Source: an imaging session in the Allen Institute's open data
# A lick-related VGLUT3-lineage neuron that moves a water spout and bursts as it nears

In this session a mouse earned water with one neuron in its motor cortex. The brighter the neuron, the faster a spout slid towards the mouth. The mouse succeeded on 58 of 71 trials, and when the task was made harder it stumbled and then recovered. That looks like an animal learning to command a cell.

The cell's activity suggests a different account. It burst when the mouse was about to lick, and it did so mainly once the spout was already on its way. Its resting glow was enough to start the spout creeping, the approach was followed by a burst, and the burst finished the job. Most of its neighbours also became active around licking, some of them well ahead of it as the spout came in. Their presumed relatives in the hippocampus fall silent during a different action, running. Here only one of the 27 recorded cells clearly ran against the crowd.

## The cells and the task

The calcium indicator, XCaMP-G, was targeted to cells that have expressed Slc17a8, the gene for the vesicular glutamate transporter VGLUT3. What is known about such cells comes mostly from the hippocampus. There they are largely inhibitory interneurons containing the peptide cholecystokinin (CCK), and they release glutamate along with GABA, although inhibition normally dominates (Pelkey and colleagues, eLife, 2020). Hippocampal CCK basket cells, which inhibit the cell bodies of pyramidal neurons, are quiet during locomotion and active at rest (Dudok and colleagues, Neuron, 2021). The cells recorded here may be neocortical relatives, but their identity was not checked. The label also marks any cell that used the gene only briefly during development.

The mouse was a head-fixed, 16-week-old male whose earlier training is not documented. A two-photon microscope followed 27 hand-picked cells about 150 µm deep in primary motor cortex, roughly upper layer 2/3. It recorded 104 seconds without a task and then 13 minutes of trials. Activity is given as the percentage change in a cell's brightness, relative to its resting level.

Each trial began with a brief tone. The mouse then had 10 seconds to bring the spout 7 mm forward, and a lick on arrival released water. One cell, the conditioned neuron, set the spout's speed whenever its brightness exceeded a threshold. The spout then stayed put for at least three seconds and withdrew just before the next tone. After a success, it did not withdraw until the neuron had gone quiet. Licks registered only when the tongue touched the spout, 98% of them in the last millimetre of its travel.

The gain, meaning the speed bought by a given brightness, was cut to 56% of its starting value after trial 13 and to 45% after trial 62. In published work on this task, mice raise the conditioned neuron's activity within tens of trials while most other layer 2/3 neurons change little (Daie and colleagues, bioRxiv, 2026).

Everything measured below comes from one session in one mouse. The mechanisms offered are interpretations.

## The conditioned neuron bursts with licking, with or without water

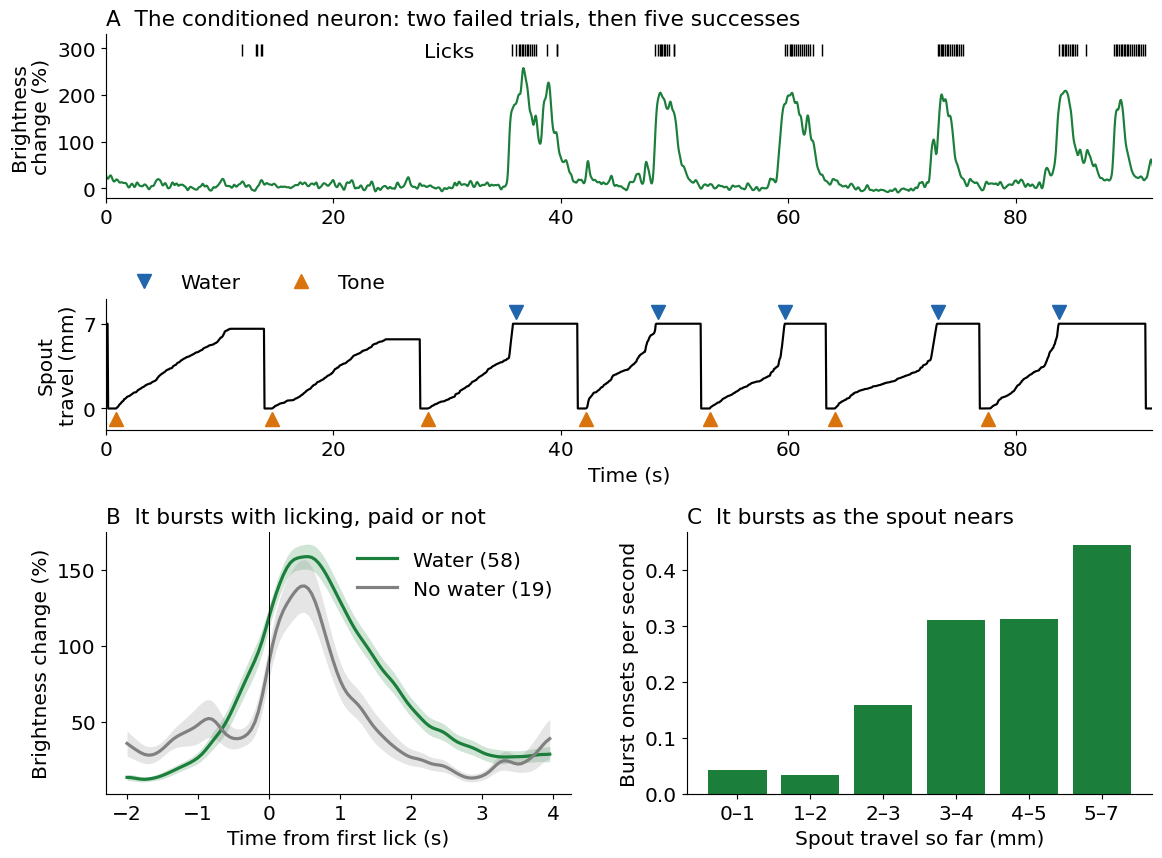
The conditioned neuron was mostly either near rest or strongly on. It produced 83 bursts, counted as rises of more than 80%. A typical burst tripled its brightness and lasted a little over 2 seconds. Licking accompanied 72 of them, including every burst that began with the spout already parked within reach. The other 11 were small and came when the spout was still far away, where a lick would have touched nothing and gone unrecorded.

Water was not needed. The cell burst in 55 of 58 rewarded licking bouts and in 14 of 19 bouts of three or more licks that earned nothing, where chance timing would give about 39%. The median peaks were nearly equal, at 195% and 189%. Four of the unrewarded bursts came on failed trials, so they were not simply echoes of a recent drink.

Rewarded bursts began about half a second before the tongue first touched the spout. That lead is partly built in, since the burst brings the spout within reach. Yet bursts in unrewarded bouts, when the spout was usually parked at the mouth, also led by about a quarter of a second. The cell then faded faster than the licking did. In long bouts its signal fell from 152% at half a second to 59% just after two seconds, while licking slowed only from 6.6 to 4.4 per second.

The cell probably receives input tied to launching a bout of mouth movements. It is not a readout of each lick, since a few licks passed with no burst at all. A forelimb or postural movement that usually accompanies licking would fit as well.

## The spout's approach seems to trigger the burst

The threshold for moving the spout lay just below the neuron's usual resting brightness, so the spout advanced even when the cell was quiet. At the middle gain it crept at 0.64 mm per second, against 5.0 mm per second while the cell was strongly active. Creep supplied a median of 40% of the journey on successful trials. Even failed trials covered a median of 5.7 of the 7 mm.

Within trials, the bursts waited for this approach. While the spout was within its first 2 mm, they began at a rate of 0.04 per second. Beyond 3 mm the rate was 0.35 per second, about nine times higher. Most trials began with a quiet cell by rule, and distance and elapsed time grow together. But distance predicted bursts better on held-out trials, and adding time did not improve the prediction. Distance still mattered after allowing for the cell's own activity in the preceding second. An approach was not required, however. Nearly three bursts in ten began between trials, and the cell burst five times before the task started.

The timing was no better than chance for earning water. The cell peaked a median of half a second after the spout had arrived, and 81% of its burst signal fell outside the periods when it could move anything. Randomly timed bursts would waste about as much, because a burst ends the trial it wins. Replaying the recorded activity through the task's rule gave 61 successes, close to the real 58. Replaying it at random times gave 62, and faster ones. With the cell held to its resting fluctuations, about 40 trials still succeeded, although the typical journey lengthened from 5.1 to 7.9 seconds. The cell's activity therefore helped, but it would have helped as much at other moments.

One possible mechanism is a positive feedback loop running through the animal. The mouse senses the spout coming and prepares to lick, that preparation excites the neuron, and the neuron pulls the spout in. The spout was never moved independently of the cell during a trial, so this loop is inferred and was not directly tested.

## Performance recovered without larger bursts

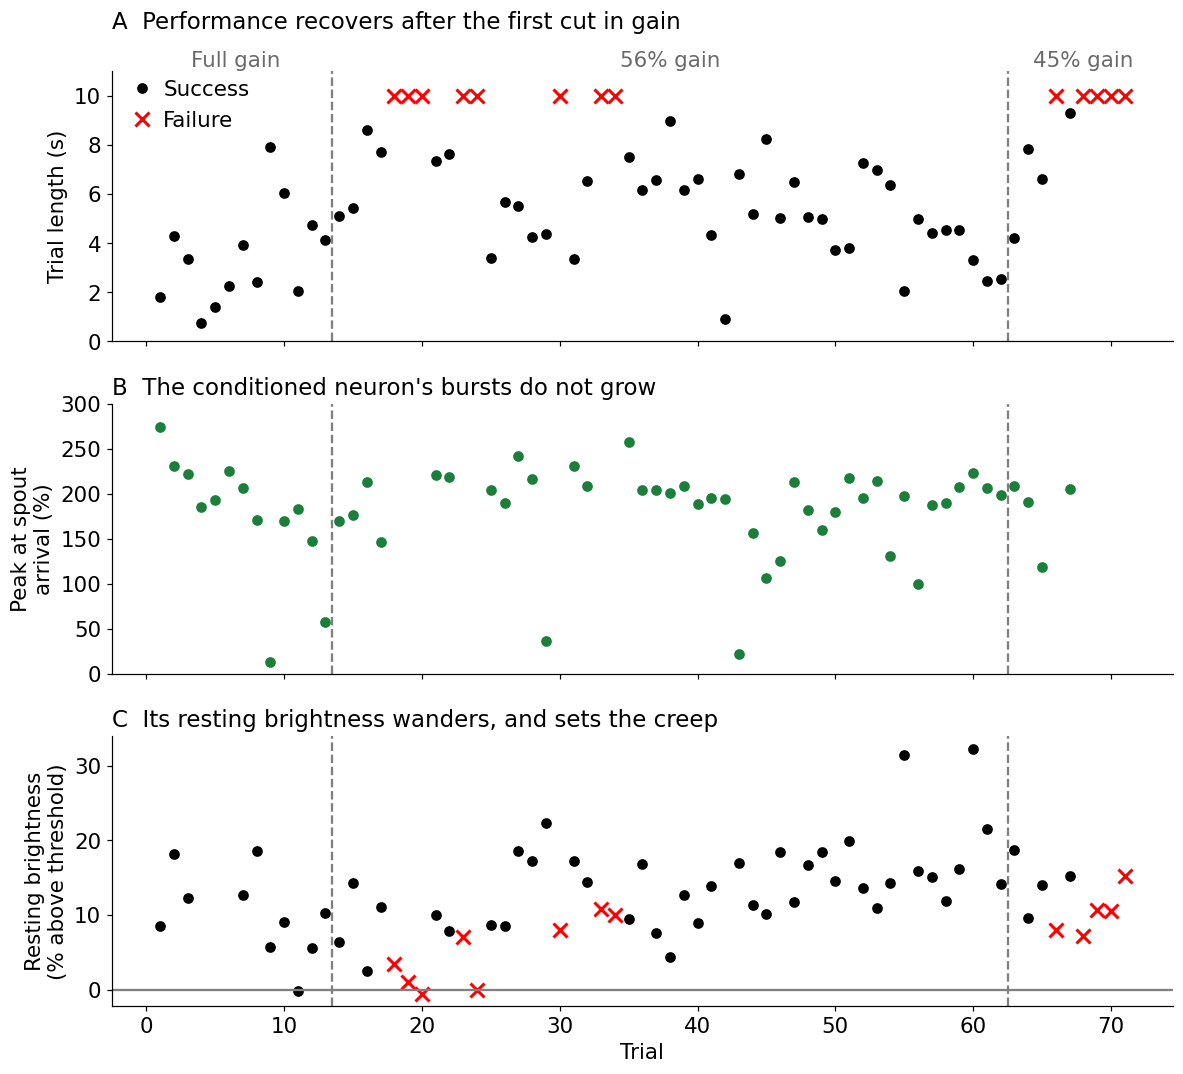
The mouse succeeded on all of the first 13 trials. After the first cut in gain it managed 16 of 24, and then 25 of 25 at the same setting. Median trial length, with failures counted as 10 seconds, fell from 7.4 to 5.0 seconds between those two stretches. After the second cut it succeeded on only four of nine.

The bursts did not grow during the recovery. Their median peak was 207% in the first stretch and 194% in the second, and they began at almost the same point in the spout's journey, 3.3 and 3.5 mm. The resting level did change. It rose by 5%, and because it sat so near the threshold, the creep quickened by about 30%, from 0.57 to 0.75 mm per second. Trials that opened with a brighter resting cell ended sooner (rank correlation with trial length, −0.62).

This rise was not special to the conditioned neuron. Of the other 26 cells, 22 also brightened, by a median of 3% across all 26, and several brightened more than it did. A change in arousal, blood flow or focus could do that.

One result does point towards learning. Once the spout had passed 2 mm, bursts began about twice as readily in the second stretch, at 0.46 per second against 0.22 (p = 0.03), although the rate fell back after the second cut. The mouse may have become quicker to answer the approach, or a faster spout may be a stronger prompt. The bursts might also have had little room to grow if the indicator was near saturation. The recovery is real, but it is weak evidence that this neuron was selectively strengthened.

## Most neighbours join in, and six rise first as the spout arrives

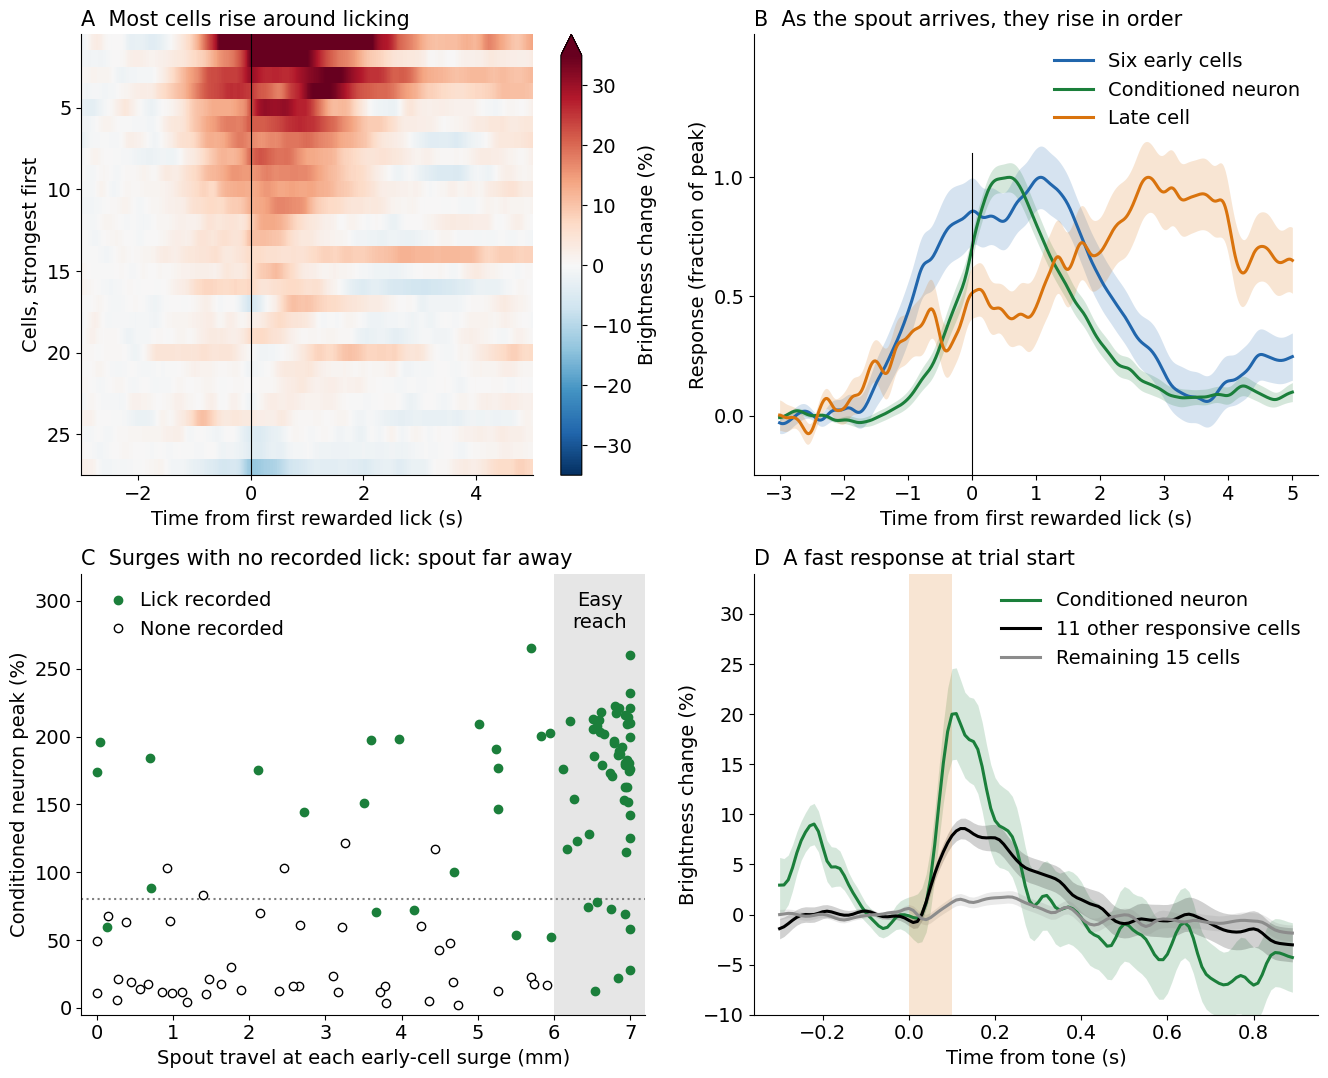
Seventeen of the 27 cells, including the conditioned neuron, brightened reliably in the first 1.5 seconds of rewarded licking, 11 of them by more than 10%. One dimmed reliably. The conditioned neuron rose by 120% on average, and the next strongest by 39%. Among the other cells, those that responded most to rewarded licking also responded most to unrewarded licking (correlation 0.88). The population mainly follows the action and its lead-up.

Six cells formed an early group. They reached half of their response 0.9 seconds before the first rewarded lick, whereas the conditioned neuron did so 0.2 seconds before. The 0.7-second lead had a 95% interval of 0.35 to 0.95 seconds, and it held when early cells were picked on half the trials and timed on the rest. It belonged to the approach, though. When the mouse licked a spout that was already parked, the same cells reached half of their response no sooner than the conditioned neuron.

At the other extreme, one cell peaked 2.7 seconds after licking began, about when drinking stopped. It stayed 11% above its earlier level after rewarded bouts and returned to that level after unrewarded ones. It is a candidate for a signal about consumption, although rewarded bouts were also longer.

The early group surged 122 times during the task, often without the conditioned neuron. Of the 55 surges with the spout in its last millimetre, all came with licking and 47 with a burst. Of the 67 with the spout farther out, only 22 came with a burst. The 45 surges with no recorded lick all fell in this second set, and just five of them had a burst. That does not show that the mouth was still, since a lick at a distant spout goes unseen and a burst itself brings the spout within reach.

A reasonable guess is that the early cells follow a broad input related to arousal or movement, while the conditioned neuron needs something more, perhaps the decision to lick. The order of activation does not show that the early cells drive it.

Licking was readable from few cells, provided they were the right ones. On a scale where 0.5 is chance and 1 is perfect, the conditioned neuron alone separated licking from non-licking moments at 0.85 in held-out data. A typical other cell scored 0.61, five scored 0.75, ten scored 0.80 and all 27 together reached 0.91. Part of the conditioned neuron's advantage comes from its fetching the spout. Counting only moments with the spout in reach, it scored 0.79, about the same as ten other cells.

## The start of a trial reaches these cells within a tenth of a second

Twelve cells brightened reliably at the tone, measured against the moment just before it. They included all six early cells and the conditioned neuron, which rose by about 20%, a tenth of a typical burst. The average signal of the other 11 was halfway up after about 60 milliseconds and peaked near 9% at 130 milliseconds. It had gone by half a second. The remaining cells averaged about 2%. The size of a cell's tone response was only loosely related to its licking response (rank correlation 0.40).

The response did not wear off over 70 trials. It did vary with recent history, averaging 9% after a rewarded trial and 1% after a failed one (p = 0.004, from 12 failures). It was also somewhat larger on trials that went on to succeed, but failures came in runs, so both differences may reflect spells of low engagement.

Such speed suggests an alerting input. Another class of cortical interneuron, the VIP cells, responds across the cortex to reward and punishment, with acetylcholine a leading candidate for the messenger (Szadai and colleagues, eLife, 2022). A similar route is possible here. A small startle could also be the trigger, as could the spout, which finished withdrawing about a tenth of a second before the tone and then began to advance.

## The shared activity predates the day's task

The cells fluctuated together. The median correlation between pairs was 0.26, and one common pattern carried 33% of the variance, against 5% when the traces were shifted apart in time. Pairs within the early group correlated at 0.62 during the task, somewhat less away from licking, and 0.68 before the task began. Across the whole population, the pairs that were most alike before the task remained most alike during it (correlation 0.81). Standing common inputs, or connections among the cells, probably set this structure.

Each cell's role was also fairly stable. Licking responses in the two halves of the session correlated at 0.86 across cells, leaving out the conditioned neuron, and responsive cells shifted their peak times by a median of 0.2 seconds.

The clearest change occurred in cells that had no control over the spout. Three members of the early group doubled their licking response, from 18% in the first half to 37% in the second. Most of the increase came as a step after the easy opening trials, with no clear trend while the gain stayed fixed. These cells may register effort or a longer wait, though the passage of time cannot be separated from either.

## One cell comes on as a surge ends

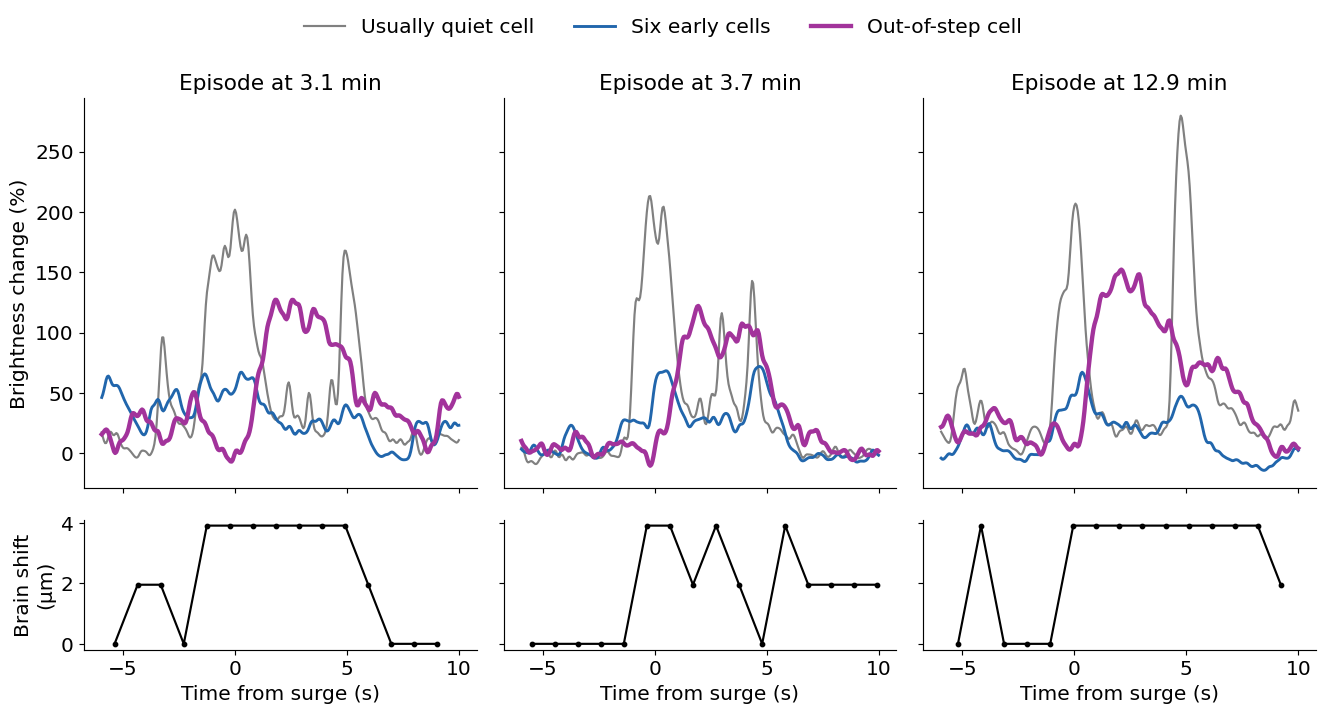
The one cell that dimmed reliably during licking, by 8%, also produced the most striking events of the session. Three times between trials, the early group surged together with a usually quiet cell, and the brain shifted by about 4 µm, suggesting a large body movement. The conditioned neuron stayed out of these episodes. The out-of-step cell stayed low during each opening surge. As the surge ended, it climbed by roughly 115% to 150% and remained high for 4 to 6 seconds, into the next trial.

Sideways displacement alone is an unlikely cause. The brain had moved before the cell rose, and at 18 other moments with the same shift along that axis the cell had its ordinary brightness. But these episodes also shifted the brain along a second axis, and it stayed displaced for most of each plateau, so a change of focus is not excluded.

A smaller version appeared more widely. After the surges with no recorded lick, this was the only cell of the 27 that climbed as the surge fell away, by about 10%, peaking about a second later. Without the three large episodes the rise was 7%. It was no longer statistically reliable once surges near a tone were excluded too, which matters because the cell also responds to the tone.

Being suppressed during action and active afterwards resembles the behaviour of hippocampal CCK basket cells. The cell may be inhibited while the local network is busy and released when it quiets. That is a guess, and an imperfect fit, since each plateau ended around a second surge and the cell did not rebound when the early group then fell to rest. The firmer observation is that this pattern was the exception. The VGLUT3 lineage in superficial motor cortex may contain several cell types, or its members may relate to licking differently from how their hippocampal relatives relate to running.

## How far the picture can be trusted

The signal sent to the spout matched the conditioned neuron's trace throughout, so the timings are good to about 20 milliseconds. No two traces shared enough frame-to-frame noise to be copies of one another. Licking shifted the brain by about 1 µm, and allowing for measured motion changed the conditioned neuron's response only from 115% to 114% at the moments when motion was sampled. That sampling was just once per second, so small responses deserve less confidence. The same allowance removed about 40% of the out-of-step cell's dimming.

Light from surrounding fibres was not subtracted and probably inflates the correlations. It is unlikely to account for the main effects. Seven weakly responding cells changed by only 1% during licking while the early group changed by 22%, and removing what the early cells shared with those seven lowered their mutual correlation only to 0.50.

Pupil size and body movements were not available, and the experimenter chose the cells, so the fractions describe this sample only. The most telling next experiment would track the tongue on video, raise the threshold above the resting level and sometimes advance the spout by machine. If the loop described here is right, the neuron should burst for an approach it did nothing to cause.

